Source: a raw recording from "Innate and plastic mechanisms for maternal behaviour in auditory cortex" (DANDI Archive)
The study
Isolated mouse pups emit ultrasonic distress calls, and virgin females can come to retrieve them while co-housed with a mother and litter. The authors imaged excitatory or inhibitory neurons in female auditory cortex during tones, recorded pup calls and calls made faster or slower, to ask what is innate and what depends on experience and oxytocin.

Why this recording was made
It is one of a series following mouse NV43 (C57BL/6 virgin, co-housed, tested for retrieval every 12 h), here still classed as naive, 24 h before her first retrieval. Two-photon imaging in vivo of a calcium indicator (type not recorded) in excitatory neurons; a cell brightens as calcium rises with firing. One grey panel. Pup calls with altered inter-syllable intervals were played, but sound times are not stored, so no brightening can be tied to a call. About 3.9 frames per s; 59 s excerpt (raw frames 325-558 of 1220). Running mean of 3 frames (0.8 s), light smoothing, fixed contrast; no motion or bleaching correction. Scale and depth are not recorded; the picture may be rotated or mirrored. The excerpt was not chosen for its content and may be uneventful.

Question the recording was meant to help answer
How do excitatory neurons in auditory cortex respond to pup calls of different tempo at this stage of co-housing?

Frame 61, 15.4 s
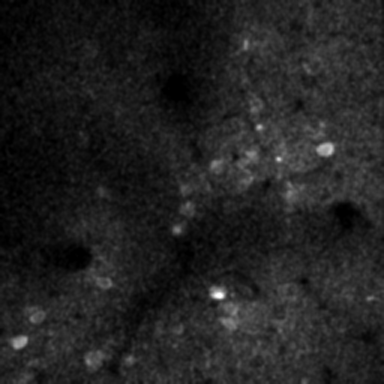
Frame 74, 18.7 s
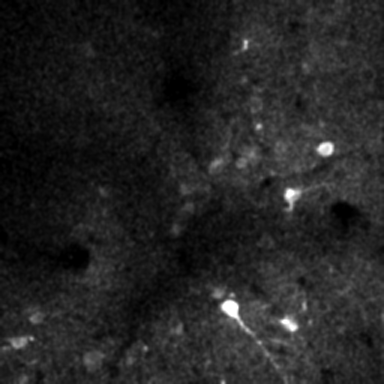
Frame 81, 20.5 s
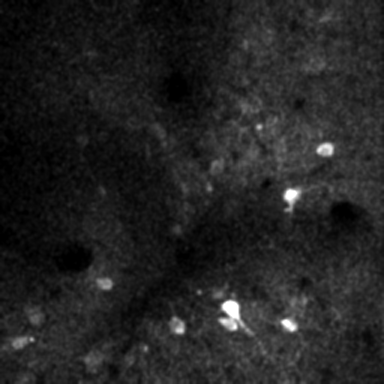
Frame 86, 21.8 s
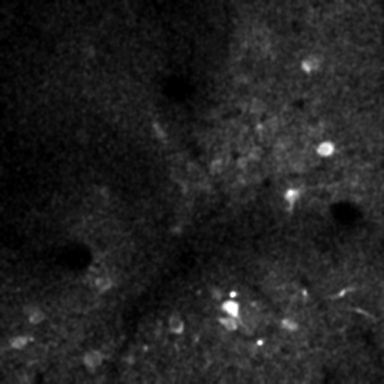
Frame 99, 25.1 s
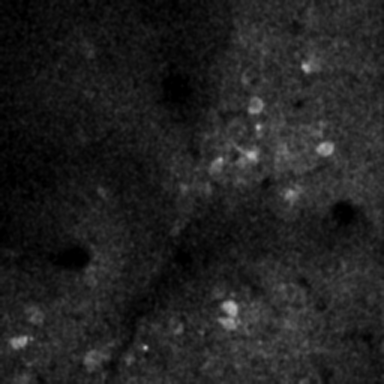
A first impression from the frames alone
One neuron fires at nearly even intervals of about 12 s, four times in a row. Seen: the same soma with the same process lights near 13.4, 25.3, 37 and 48.5 s. The notes describe these as separate events, but their spacing is close to 12, 12 and 11.5 s. It then peaks early, near 55 s. Inference: in this irregular population, such regularity could mean locking to repeated call blocks, a slow brain-state cycle, or chance. The 37 s bout has two peaks (36.9 and 38.9 s), and no matching bout is visible near 1.5 s. Both weaken strict periodicity.

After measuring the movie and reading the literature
One neuron's four evenly spaced bursts, possibly chance
A nerve cell in a mouse's hearing cortex lit up four times about 12 seconds apart, but the next burst came after only 6 seconds and the same cell kept no such beat in another one-minute excerpt, so a lasting rhythm is not supported and chance is the likeliest, though unproven, explanation.

The two tests that would decide this cannot be run: sound times are not stored, and only 234 of 1,220 raw frames are available. What follows concerns one neuron in one 59 s excerpt.

An excitatory neuron in the auditory cortex of a virgin mouse brightens in five bouts, and three of its four intervals are near 12 s (12.02, 11.74, 11.28 s). The bouts are real: soma and process light together, the image barely moves, no frames repeat, and a neighbouring soma has another time course. The running mean blurs onsets but cannot create bouts.

The pattern soon fails. The fifth bout follows after 6.37 s, the third is double, and the first 12.7 s are silent. The autocorrelation is 0.39 at 11.8 s and about 0.11 at 24 s, where a seeded rhythm keeps 0.52.

The same cell can be recognised in one other recording, from the same mouse and stage. It bursts at 9.9, 23.7 and 26.8 s and then has no full bout for 32 s. So the beat repeats in 0 of 1 movies where it could be tested. Its first interval there, 13.8 s, is not far from 12 s, but nothing follows it.

Could luck explain the run? The cell was picked because it looked regular. With bout times randomised, an equally even run appears among this movie's 14-17 multi-bout cells in 6-9% of simulations, and among 58-69 cells of six movies in 22-28%. A coarser detector gave 15% and 48%. Against luck, the sharper measure makes this cell the most regular of all of them. Chance is therefore the likeliest reading, about 65%, and not a demonstrated one.

A shared cause is not excluded. Other cells do not fire with it (6 coincidences, 13 expected). Without it, their onsets carry a weak 12 s component (p about 0.01) roughly opposite in phase, but many other periods pass too, and across 23 periods the value is 0.16. EV38 reaches 0.026 on the same test. No phase shared between movies was found at the trial periods tried, but that test misses locking in 5% of onsets and often in 10%.

Irregular bursting between silences is established for cortical pyramidal cells, in rat prefrontal cortex. Slow periodic calcium activity is known in the accessory olfactory bulb. What remains new is three intervals in one cell, too little to be a finding. The source paper could not be opened, so whether it shows this cell is unknown.

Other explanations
Call locking, directly or through call blocks (about 14%). The decisive test, alignment to sound times, cannot be run because they are not stored. For: the cell is in auditory cortex during call playback; a component near 12 s is also nominally present in the NV115 and EV38 movies (p about 0.004 and 0.001; family-wise 0.31 and 0.026), which a shared protocol could give. Against: intervals shrink steadily by a total of 0.74 s, about three frames; no shared phase across movies at the 13 integer periods tried (lowest p=0.04, 24 frames, uncorrected; 46-47 frames not tried there). That test detects 20% of locked onsets every time but 10% only 42% of the time and 5% never, so sparse locking would be missed.
Slow network or brain-state cycle (about 10%). For: the weak 12 s component in other cells, roughly opposite in phase to this cell (about 6.3 s apart, R=0.19). Against: many periods, 32-77 frames, pass p<0.05 in this movie and 4-8 periods in every other one, so shared events alone produce such values; 12 s is not the strongest (32 frames is). Simultaneous firing is absent: 6 coincident onsets against 13.1 expected, which does not exclude opposite phase. Bout 4 alone has 4 coincident onsets.
Cell-intrinsic slow rhythm or slow recovery between bursts (about 10%). For: clean onsets from baseline in bouts 1-4. Against: the 6.37 s interval from a raised baseline, the double bout 3, and rec_15981031. No intracellular or silent-period test is possible.
Motion, focus, display or neighbour light (about 1%). Against: small drift, stable neighbouring spot, and a neighbouring soma with a different time course.

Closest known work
Nearest for the ordinary reading: PMC3693071 (passages opened). All pyramidal neurons recorded in rat prefrontal cortex, L2/3 and L5, showed sparse irregular spiking, with bursts between episodes of relative silence in 50-125 s recordings. Same: irregular bursts separated by silence in cortical pyramidal cells. Differs: rat, other area, spikes not calcium; no claim about an evenly spaced run.
Nearest for the rhythm reading: PMC7244196 (passages opened). Mouse accessory olfactory bulb shows periodic calcium activity at rest, 0.03-0.5 Hz per glomerulus, a band that includes 1/12 s. Differs: other region, dendritic units, minutes of data.
PMC10781645 (passages opened): entorhinal cells oscillate below 0.1 Hz in population sequences not seen in visual cortex.
PMC2214813 (passages opened): sparse activity in awake rat auditory cortex, no rhythm in the passages read.
PMC8387235 (passages opened): auditory cortex of co-housed virgins by tetrodes and photometry, no single-cell rhythm in the passages read.
Left as new: only the unexplained run of three intervals in one cell, too short to be a result.

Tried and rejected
Recovering the call schedule by folding pooled onsets: no common phase, with limited power below 20% locked onsets. A 10-frame period in rec_15981039 (z=10.4) did not share phase across movies (p=0.68). Coincident firing with other cells: none in excess. Locking of the other cells at 12 s: nominal p=0.011-0.015, not accepted after allowing for 23 periods (family-wise 0.16) and because many periods pass; EV38 survives that correction (0.026) but not a further one for six movies. Tracking into rec_15981039: match too poor. Literature on periodic bursting of single neocortical cells: nothing closer found. Not possible here: alignment to sounds, a silent recording, the remaining raw frames.

